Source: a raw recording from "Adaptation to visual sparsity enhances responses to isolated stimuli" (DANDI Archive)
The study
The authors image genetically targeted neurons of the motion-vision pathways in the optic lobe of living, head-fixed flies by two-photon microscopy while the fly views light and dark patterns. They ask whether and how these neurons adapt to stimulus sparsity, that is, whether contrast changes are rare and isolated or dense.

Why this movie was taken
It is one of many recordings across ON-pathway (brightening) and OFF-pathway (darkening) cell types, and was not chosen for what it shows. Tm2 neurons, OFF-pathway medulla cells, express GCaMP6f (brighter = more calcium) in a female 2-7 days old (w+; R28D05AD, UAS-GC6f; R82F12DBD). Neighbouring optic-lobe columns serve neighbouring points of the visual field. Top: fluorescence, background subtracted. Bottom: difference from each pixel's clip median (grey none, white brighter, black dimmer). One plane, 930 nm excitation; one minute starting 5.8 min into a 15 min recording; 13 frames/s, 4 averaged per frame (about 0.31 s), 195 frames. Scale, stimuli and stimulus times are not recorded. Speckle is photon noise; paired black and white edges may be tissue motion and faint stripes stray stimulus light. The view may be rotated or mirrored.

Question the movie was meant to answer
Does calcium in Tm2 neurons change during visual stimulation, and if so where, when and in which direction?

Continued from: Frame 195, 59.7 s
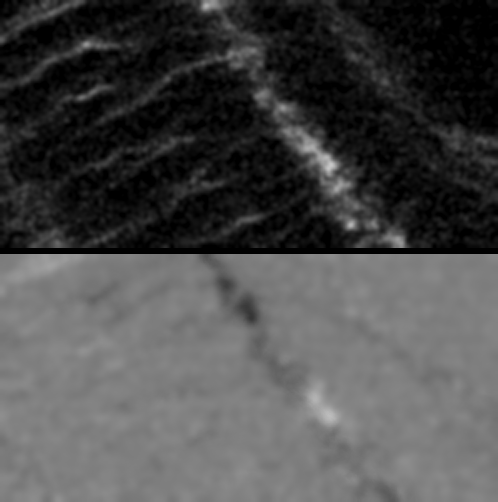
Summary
Tm2 neurons, one per column, carry local darkening signals from lamina inputs toward T5 in the lobula (known from other work, PMC4496578, PMC6338461). Here their input-side neurites join a band of arbors, probably in M9, with some axons continuing beyond it. Calcium in this band rose and fell repeatedly. Some rises were local: one group of columns at 6.8 s, the far end at 24.0, 32.0 and 40.6 s, mid-band at 28.9 s, mid-band through edge clusters at 33.5 and 35.4 s, and mid-band with a separate edge cluster at 59.4 s. Others spanned most of the map, at 11.7 s (the strongest), 22.5, 36.9, 38.8 and, more weakly, 55.7 s. Most faded within a few tenths of a second to about a second, often unevenly. Twice, at 12.6 to 13.8 s and 45.5 to 46.8 s, every column sat low and nearly unchanging. Activity differed around these flat lows: mid-band exceeded about 55% of its largest rise in 59% of frames before the first, 21% between them and 5% after the second, when responses were mostly brief and local. Neurites changed with arbors, suggesting whole-cell depolarisation, probably driven by local darkening.

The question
Partly answered. Tm2 calcium clearly changes, in both directions relative to median, mainly in the arbor band and more weakly in neurites and output-side fibres. Opposite signals along one band, as at 24.0, 45.2 and 59.7 s, argue against focus drift as the sole cause, and measured tissue shifts were small. The two flat lows have the same level within a few per cent, so bleaching is negligible, and they probably show undriven baseline. Hardly any other low went clearly below them, so the dips relative to median need no inhibition, although brightening is known to lower Tm2 calcium in other flies (PMC8371135). Without stimulus times, the movie cannot show that darkening caused the rises, nor whether the sparser responses after 47 s reflect adaptation or a sparser stimulus.

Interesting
1. Columns raised together often fell at different times, and the order changed: far end first at 23.1 and 37.5 s, last by 57.8 s, after a second peak there at 56.9 s. This suggests differently timed input rather than fixed clearance rates. Confidence is moderate. Map each column's receptive field, then test whether the logged stimulus predicts the order.

2. The flat lows begin about 33 s apart, and another Tm2 fly in this dataset shows two flat lows with about the same spacing. The stimulus may run in blocks with pauses, so that the three stretches of activity are different blocks. Confidence is moderate for a pause, low for a change in sparsity. Align the calcium with the stimulus log, then compare responses to identical local darkenings in sparse and dense blocks.

3. A far-end arbor, its input neurite and a curving output-side fibre rose and fell together through the minute (correlation with the arbor 0.86 and 0.77, strongest at no delay), while mid-band arbors matched those fibres less (0.36 and 0.51). They are probably one Tm2 cell whose calcium rises along its length. Confidence is moderate, because thin fibres are faint and movement affects them. Label single Tm2 cells with GCaMP and a calcium-insensitive red marker, and image faster to look for delays.

